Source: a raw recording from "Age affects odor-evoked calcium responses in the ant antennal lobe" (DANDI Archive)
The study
The authors use two-photon calcium imaging in living clonal raider ants (Ooceraea biroi) to ask whether odour coding in the antennal lobe differs between young, nurse-like ants (about two weeks old) and older, forager-like ants (about two months old). Ants received five general odorants, two alarm pheromones or paraffin oil solvent.

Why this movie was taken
It is one of many recordings in that collection, not chosen for what it shows. It is a young worker (20 days old, clonal line B) given 48% ethylpyrazine, a general odorant, triggered from 2.4 to 7.4 s. GCaMP6s (ObirOrco-QF2, 15xQUAS) reports calcium in Orco-positive olfactory sensory axons in the glomeruli. Right antennal lobe; up is lateral, right is anterior. Top row: mean of 4 planes 25-70 µm deep; bottom row: mean of 4 planes 85-130 µm deep, with separate contrast. Left: fluorescence. Right: dF/F against the first 3 volumes (dark grey no change, brighter a rise, black a fall of 25% or more). 40 volumes, 1.21 s apart, 0 to 47.18 s; 0.385 µm per pixel. Only 8 of 33 planes are used, so some glomeruli are missed. Planes are aligned in x and y only: depth shifts can cause flicker or lobe-wide bright and dark mottling, and bleaching can cause slow dimming; neither is corrected.

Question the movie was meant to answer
Does calcium in the antennal lobe change around the ethylpyrazine stimulus, and if so where, when and in which direction?

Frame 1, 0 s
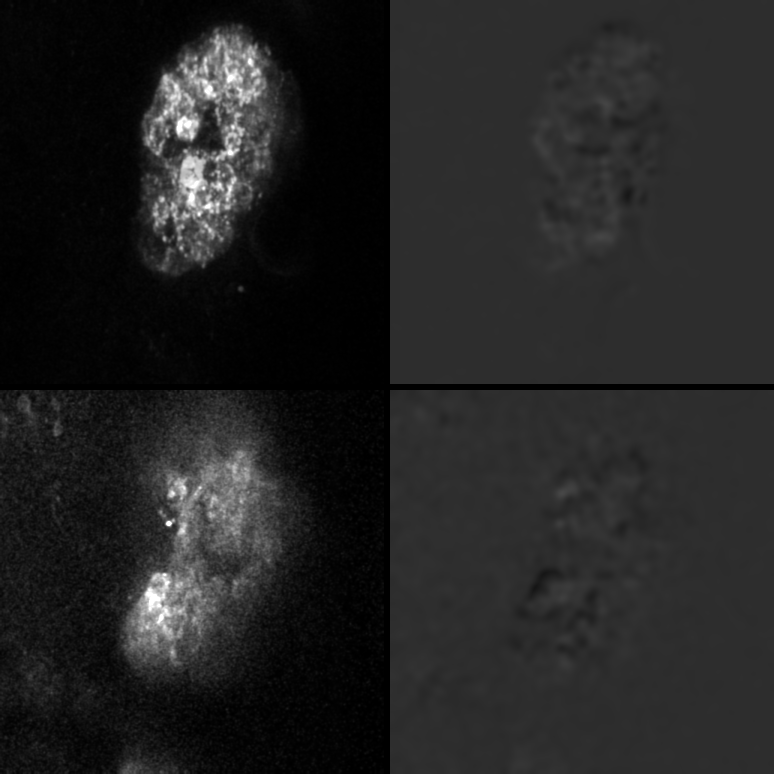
The olfactory sensory axons of this young worker are at rest, about two volumes before the ethylpyrazine trigger. Their cell bodies lie in the antenna, where each neuron usually expresses one odorant receptor together with the co-receptor Orco, forming an odour-gated cation channel. Axons sharing a receptor generally converge on one glomerulus, and clonal raider ants have about 500 of these. When an odour excites the neurons, spikes reach the terminals and open calcium channels, triggering transmitter release onto projection neurons and local interneurons. GCaMP6s reports that presynaptic calcium, not the output of the lobe. A fall is also possible, if receptors are inhibited or interneurons suppress the terminals.

In the shallower planes, axon terminals fill a tightly packed mosaic of glomeruli around a darker centre, probably neuropil or tracts with few labelled axons. Two central glomeruli stand out, and in the deeper planes a posterior-medial group does. Resting brightness combines axon density, sensor expression and basal calcium, so these need not be more active.

The dF/F maps show only faint mottling without a glomerular focus, as expected because this volume is part of the baseline. The test is whether ethylpyrazine recruits a few glomeruli or many, and in which direction.

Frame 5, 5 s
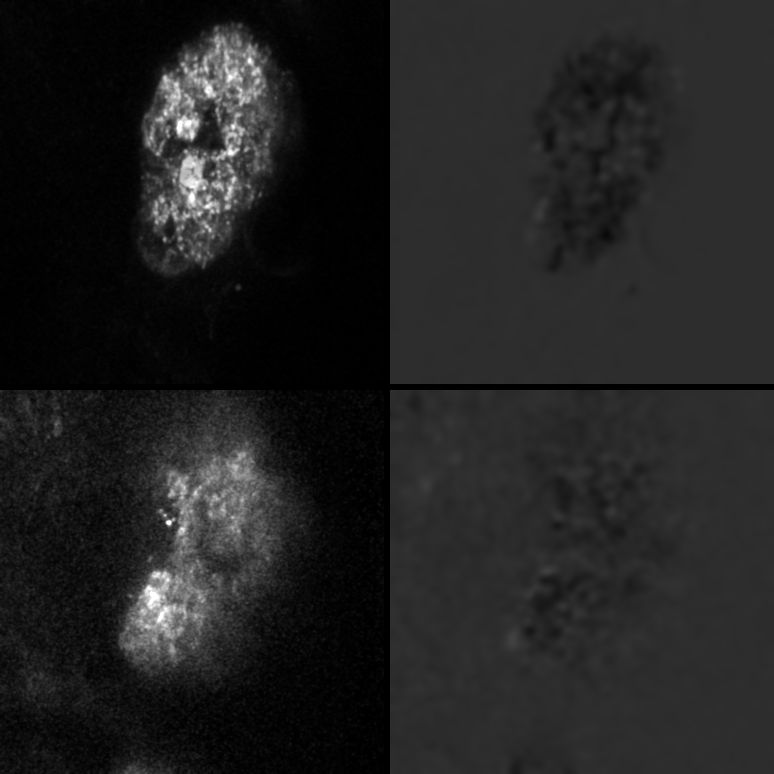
Ethylpyrazine has been on for about 2.6 s by the trigger timing, yet no glomerulus shows a clear calcium rise. The GCaMP6s signal is instead falling across the lobe, by about 7% in the shallower and 4% in the deeper glomeruli at 5 s. This decline had already begun before the trigger, at about 2% per volume, and a recording of the same ant given propionic acid starts with nearly the same decline. Most of it is therefore probably early bleaching of the sensor rather than an answer to the odour.

A real fall would mean less calcium in resting axon terminals, either because the odour inhibits many receptors or because GABAergic local interneurons suppress the terminals, as shown in flies (PMC4994068). Neither should begin before the odour. The fine axonal texture of the shallower lobe has hardly changed, so a large depth shift is also unlikely so far, and the faint fibre medial to the lobe was already visible at 2 s.

A slightly steeper fall than with propionic acid leaves room for weak inhibition. A glomerulus-shaped change lasting several volumes would be stronger evidence of an odour response.

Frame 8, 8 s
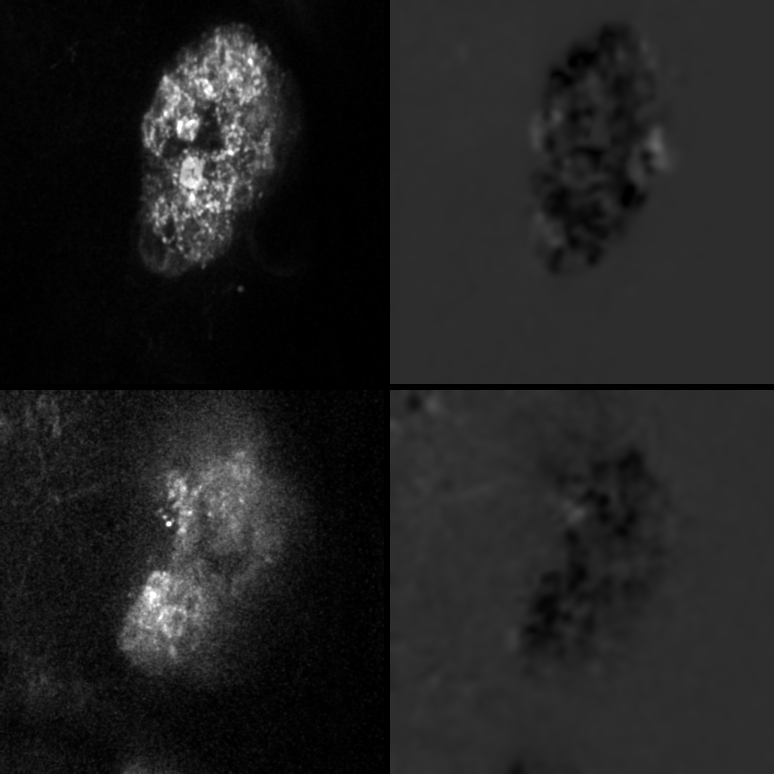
A small group of axon terminals at the anterior edge of the shallower lobe is now brightening while most of the lobe stays dim. The anterior rise is faint from about 6 s and reaches about 24% at 8 s, roughly 1 s after the trigger ended. A second patch, at the posterior edge of the shallower lobe, just begins to rise at 8 s, and a weaker rise sits at the posterior side of the deeper lateral glomeruli from 6 to 8 s. If real, neurons expressing only a few receptors are passing calcium into their terminals.

Movement is a weaker explanation than it looks. The anterior axons were already faintly visible at rest and brighten in place, while fine texture across the shallower lobe changes only slightly. The spot medial to the lobe vanishes at 6 s and returns by 7 s, so small depth shifts do occur, but the anterior rise keeps growing through them. In a second ethylpyrazine recording from this ant the same patch rises by about 24% at 7 s and 30% at 8 s; with propionic acid it does not. An odour response is therefore probable.

The wider loss has levelled off at about 9% in the shallower planes but deepens to about 12% in the deeper ones. It still looks more like bleaching and drift than coordinated inhibition.

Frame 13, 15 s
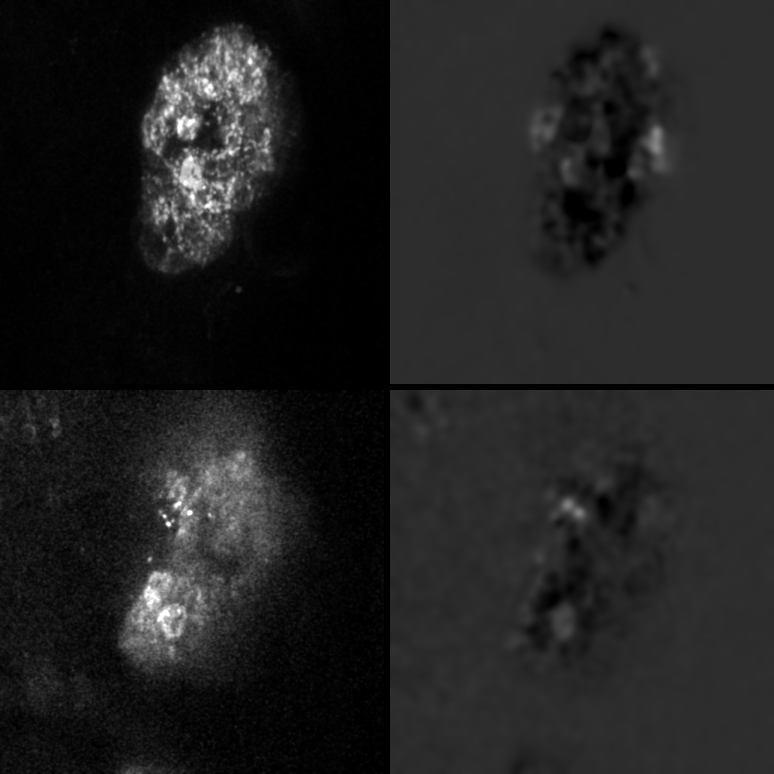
Selected groups of axon terminals now hold a raised GCaMP6s signal, although the odour trigger ended about 7 s ago. The anterior shallow patch nearly doubles, from about 24% at 8 s to 45% by 11 s, and then stays level. A patch at the posterior edge of the shallower lobe climbs to about 20% by 10 to 11 s and also holds, and a deeper medial glomerulus rises by about 10% from 10 s. Paired spots in the posterior-lateral deep terminals also brighten.

Lingering ethylpyrazine or prolonged firing could sustain presynaptic calcium. A rise that outgrows the trigger is not unusual here: in other young ants, responses to ethylpyrazine and to 3-hexanone kept growing until about 13 to 20 s. The anterior, posterior and deep medial rises all recur with similar onset in this ant's second ethylpyrazine recording, whereas the same places dim with propionic acid. That makes an odour response the likelier reading. The posterior-lateral spots do not repeat as cleanly and may be tissue shifting into the planes.

The medial and central shallow losses deepen into dark patches, but the medial patch also dims with propionic acid. They are probably bleaching and slow depth drift, with interneuron suppression possible.

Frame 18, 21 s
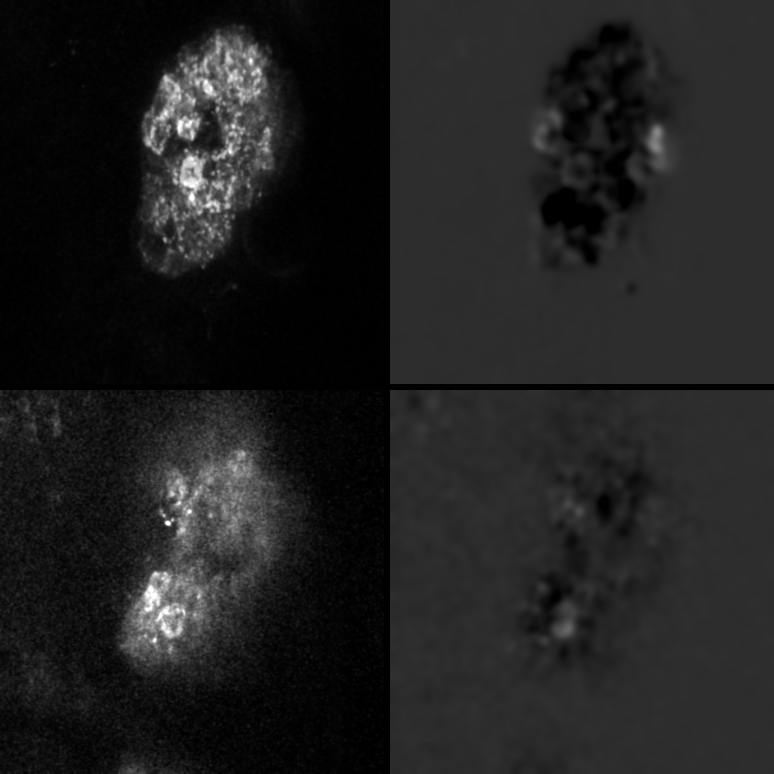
The anterior and posterior shallow axon terminals keep their raised signal 13 s after the trigger ended, at about 40% and 14%, and the deeper medial glomerulus stays raised. This is compatible with slow decay of odour-driven calcium: in this ant's second ethylpyrazine recording the same three places are also still raised at this time.

Not every change is calcium. In bees, and probably in ants, sensory axons end mainly in a glomerulus's outer shell, so a slice near its cap looks filled and one through its middle looks ringed. The brighter medial of the two central shallow glomeruli shows a clearer dark core at 21 s than at 15 s, with a matching ring in dF/F; a similar core was glimpsed at 6 s. Such shape changes fit small depth shifts, and the dimmer spot outside the lobe agrees. Yet that spot comes and goes between volumes while the anterior rise stays high, so shifts of this kind do not set its level.

Losses in the medial glomeruli merge into a larger patch and the posterior-lateral deep spots fade. Slow drift and bleaching probably contribute most, since losses also develop without ethylpyrazine. Interneuron suppression remains possible.

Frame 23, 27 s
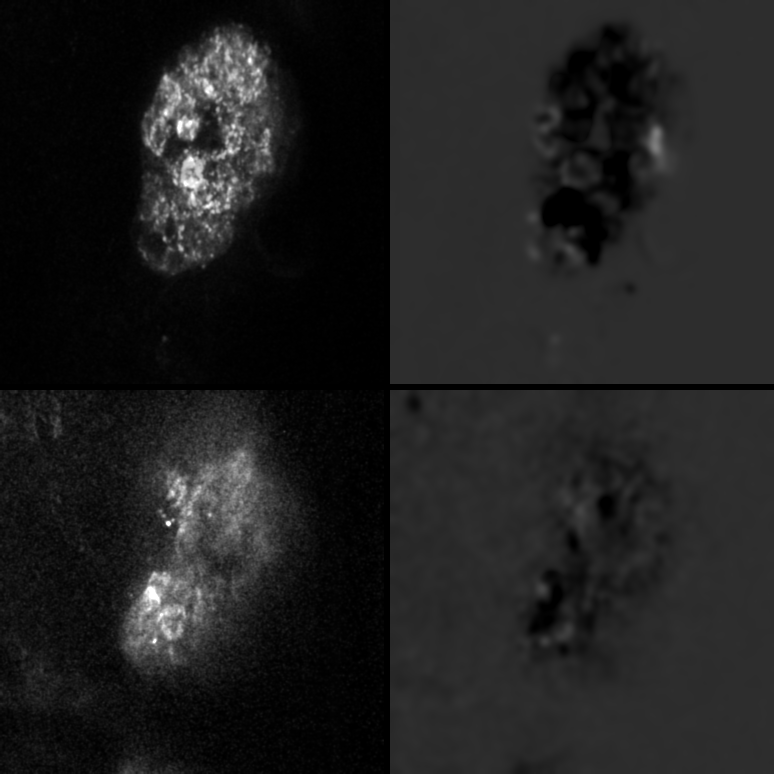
Two of the raised groups of axon terminals fall back 15 to 19 s after the trigger, while the anterior one stays high. The posterior shallow patch declines smoothly, from about 14% at 21 s to 2% at 27 s, as expected if odour-driven calcium is clearing. In this ant's second ethylpyrazine recording it follows nearly the same slow decline. The anterior patch holds at about 36%. Glomeruli fed by different receptors often differ in how long they respond, and prolonged responses after odour offset also occur in the projection neurons of another ant (PMC2841603).

The deeper medial glomerulus is still raised by about 13% at 24 s, then returns to baseline at 25 to 27 s as its ringed shell dims. That drop is abrupt, and the same glomerulus stays raised in the second recording, so a depth shift may have ended it early. One sign of movement is a small spot that appears medial to the lobe at 27 s, outside the glomeruli. Gut or head muscle contractions or haemolymph pressure might cause such shifts, though none is visible.

The large medial loss persists in the shallower planes. It is not specific to ethylpyrazine, so bleaching and drift explain it better than lasting inhibition.

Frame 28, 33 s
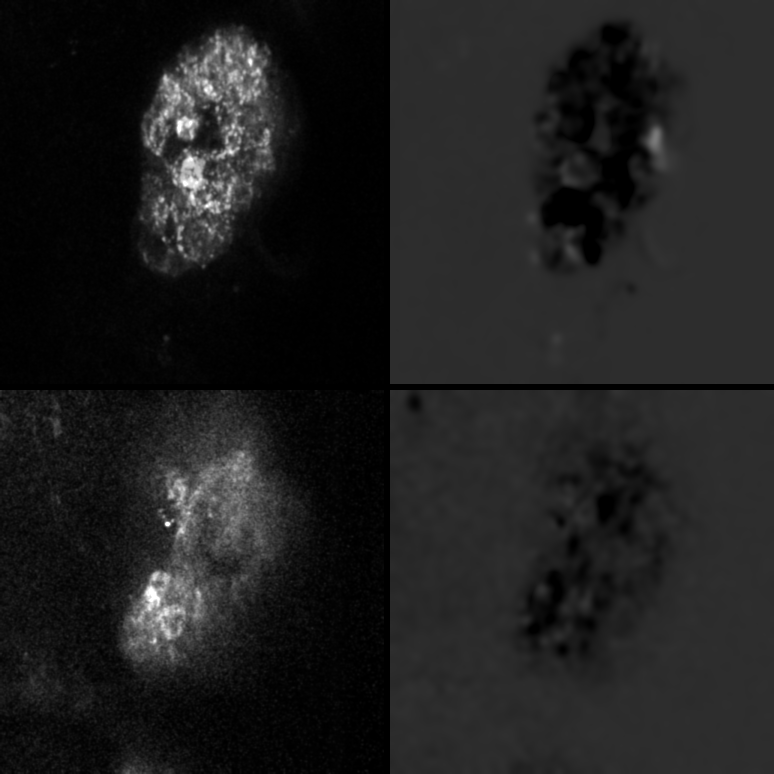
The anterior axon terminals remain raised about 25 s after the trigger ended, at roughly 32%, while the other rises have gone and losses spread. The ring-shaped patch at the shallower lobe's posterior edge has sunk to baseline or just below it, and weak posterior-lateral rises in the deeper lobe give way to patchy dimming. The large medial loss in the shallower planes persists.

The anterior rise does not behave like movement here. It dips at 29 to 30 s and recovers by 31 s, whereas the small spot medial to the lobe is still clear at 29 s, vanishes at 30 to 31 s and returns at 33 s. The two are out of step. In this ant's second ethylpyrazine recording the same anterior patch is also still raised, by nearly 40%. Prolonged firing, or odour lingering at the antenna, could keep calcium high in these terminals; this movie cannot separate the two.

The spreading loss is gradual, reaching about 19% in the shallower lobe, which suits bleaching and slow drift. The deeper axons show sharper rims and a clearer curved boundary, consistent with a small change of depth. Interneuron suppression this long after the odour remains possible.

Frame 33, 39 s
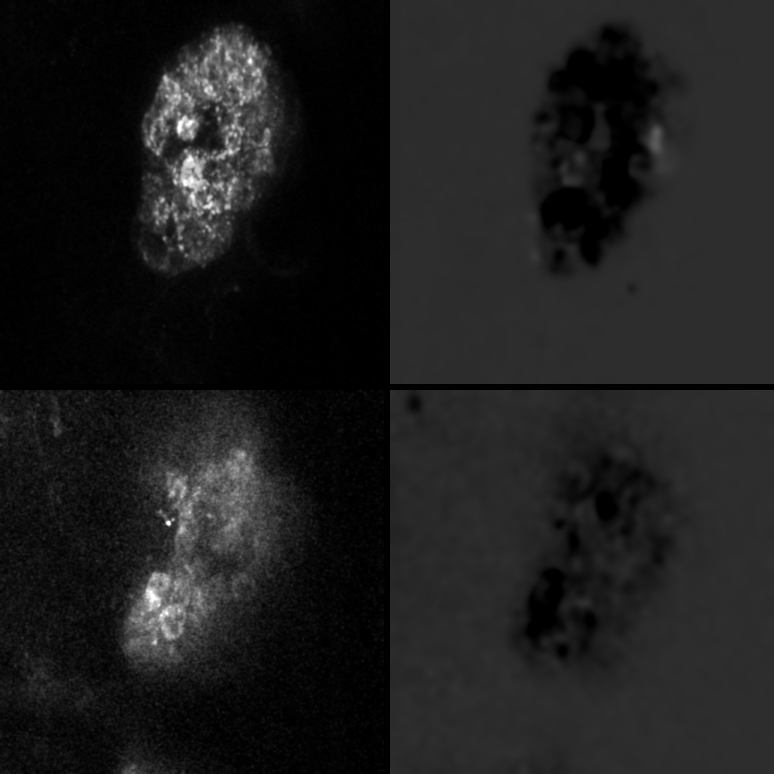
The axon terminals drift further below their resting signal about 31 s after the trigger ended, with no sign of recovery. In the deeper posterior-medial glomeruli, dark patches join into a nearly solid loss at about 35 to 36 s and then hold. The underlying change is modest, from about a 15% to an 18% mean fall in that region, because the map reaches black at 25% and makes a gradual decline look like a step. Bleaching with slow depth drift is therefore enough; a sudden onset of interneuron suppression need not be invoked. The curved boundary of the deeper lobe blurs into granular texture by 39 s, which fits a small shift.

In the shallower planes, losses join across the lateral and anterior glomeruli, crossing glomerular borders. The anterior rise narrows and weakens from about 32% to 20%, but survives, although the small spot medial to the lobe vanishes at 34 s. In this ant's second ethylpyrazine recording the same patch also weakens but stays raised at this time. A slowly fading calcium response in these terminals remains the likelier reading, superimposed on the general dimming.

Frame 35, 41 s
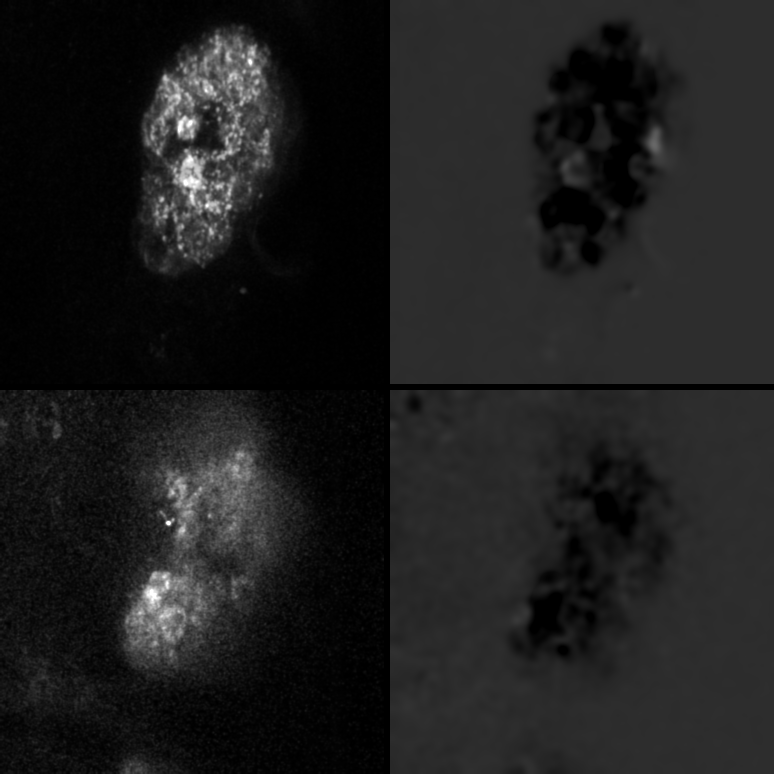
The axon terminals stay below their resting signal about 33 s after the trigger ended, and small local changes reverse from one volume to the next. In the deeper posterior-medial glomeruli, fine axonal texture sharpens at 40 s beside a brief point-like rise at the posterior edge, then blurs by 41 s as that rise fades. The loss there becomes more broken, while dimming extends into the tissue between it and the lateral glomeruli. Calcium could change this quickly, but alone it should not sharpen and blur the tissue, so small depth movements are likelier.

Outside the shallower glomeruli, the spot present medial to the lobe since the start, a different one from that seen at 27 to 33 s, is clear again, and its dF/F loss has largely gone, also suggesting a shift of the sampled depth. The anterior rise changes little as the spot returns, from about 19% to 25%, so it does not simply track depth. Prolonged calcium elevation there remains probable, but nothing new follows ethylpyrazine.

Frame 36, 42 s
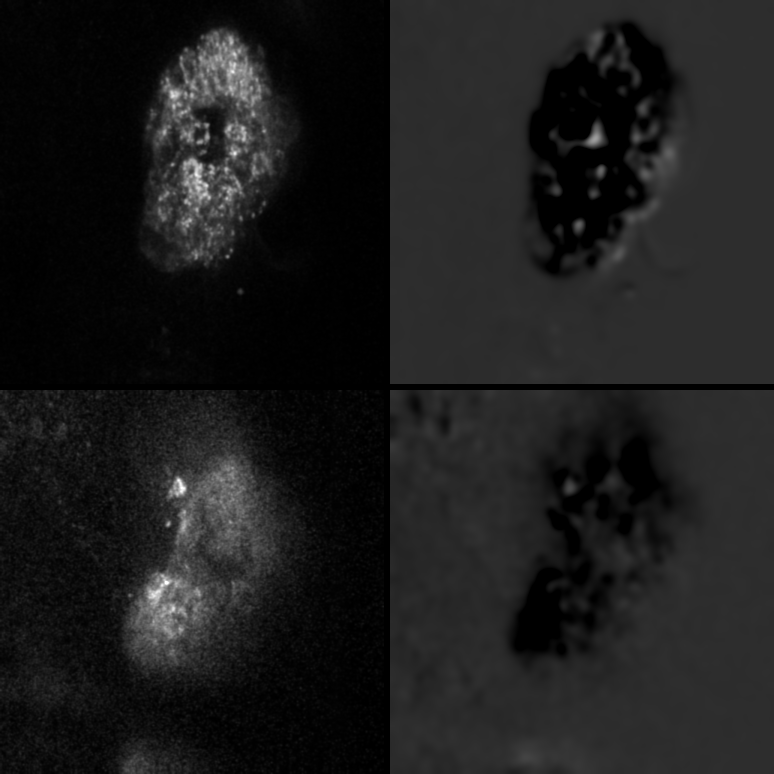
The antennal lobe appears to move abruptly within about one volume, 35 s after the trigger ended, and the sampled axon terminals change with it. In the shallower planes, the lateral of the two central glomeruli turns from a nearly solid cluster into a small ring around a dark core. A second glomerulus becomes distinct across the dark centre, on its anterior side, while dim tissue extends the anterior edge. Calcium could brighten or dim these axons, but it should not redraw several structures together.

Losses now cover most of the shallower lobe, whose mean signal drops from about 21% to 36% below rest, and become solid in the deeper posterior-medial glomeruli. Such a sudden fall is too fast for bleaching, and interneuron suppression would not explain the new anatomy. The small spot outside the lobe barely moves, so tilt or deformation is probably involved, perhaps from muscle contraction.

The anterior rise breaks into a weaker rim along the displaced edge. The terminals that carried it have probably left the sampled planes, so this volume says nothing about their calcium.

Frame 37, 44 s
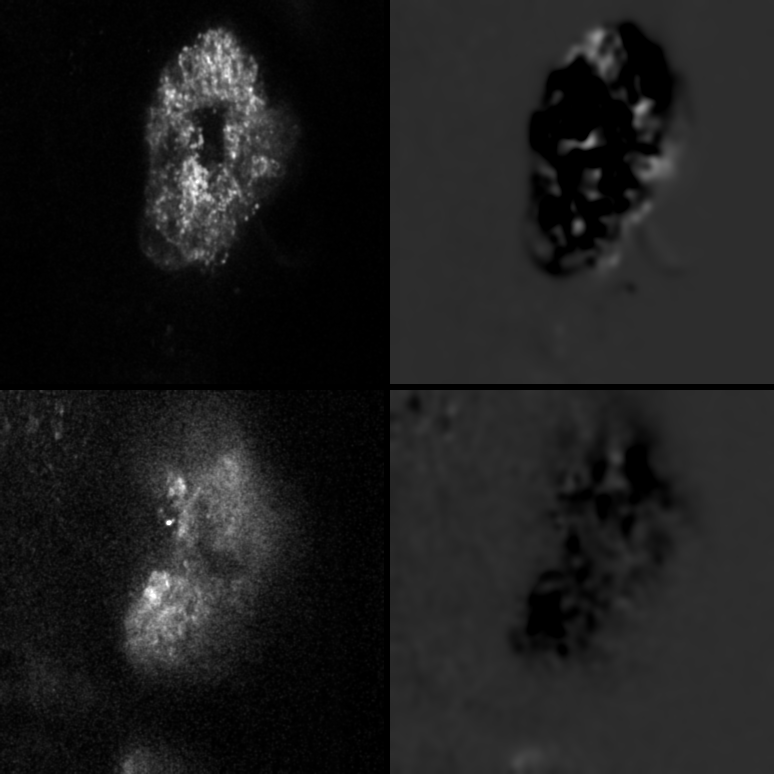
The antennal lobe is still moving 36 s after the trigger ended, carrying different parts of the axon mosaic through the sampled planes. In the shallower lobe, the small ring lateral of the central pair opens into a partial arc, and the glomerulus that had just become distinct across the dark centre flattens into a strip along its edge. Meanwhile a small ringed glomerulus comes into view near the anterior edge, and the anterior rise becomes a compact patch there again. That patch looks like a focal odour response, but it comes with new anatomy, so newly sampled axons explain it better than calcium entry.

The deeper posterior-medial glomeruli regain signal at their posterior edge, breaking up their solid loss, which is too patchy for a coordinated release from inhibition. The spot outside the lobe, steady at 42 s, has now almost vanished, so the displacement is not confined to the lobe. No change here can be assigned to ethylpyrazine.

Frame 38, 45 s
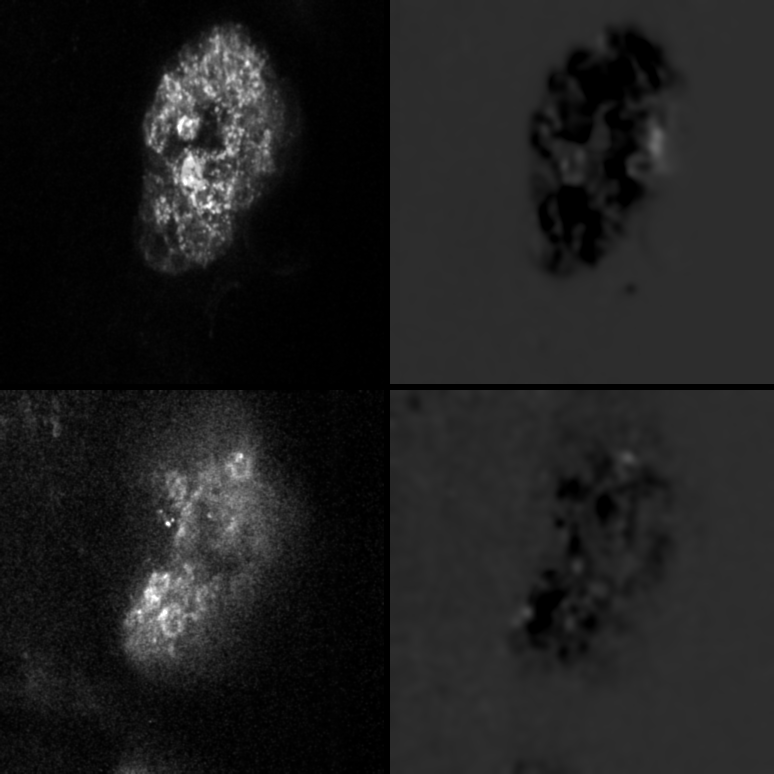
The antennal lobe springs most of the way back about 38 s after the trigger ended, bringing familiar axon terminals back into the sampled planes. In the shallower lobe, the two central glomeruli are compact and bright again; the lateral one was only a partial arc at 44 s. The small ringed glomerulus near the anterior edge is gone, and the lateral-edge rise seen at 44 s vanishes within this one volume, as expected if newly sampled axons had produced both.

The narrow anterior streak returns to its old place at about 27%, close to the 25% it held just before the shift. The same terminals therefore still look raised once they are back in the planes, which supports a lasting change in them.

The deeper glomeruli sharpen into several rings, laterally and posterior-medially, while their losses shrink. Release from interneuron inhibition could restore calcium but not this anatomy. A fine fibre appears medial to the lobe while the spot outside it stays lost, so the return is not quite complete. The extra loss at 42 to 44 s was thus displacement. The shallower lobe is nevertheless still about 20% below rest, as it was before the shift, and that slower loss needs another cause such as bleaching or gradual drift.

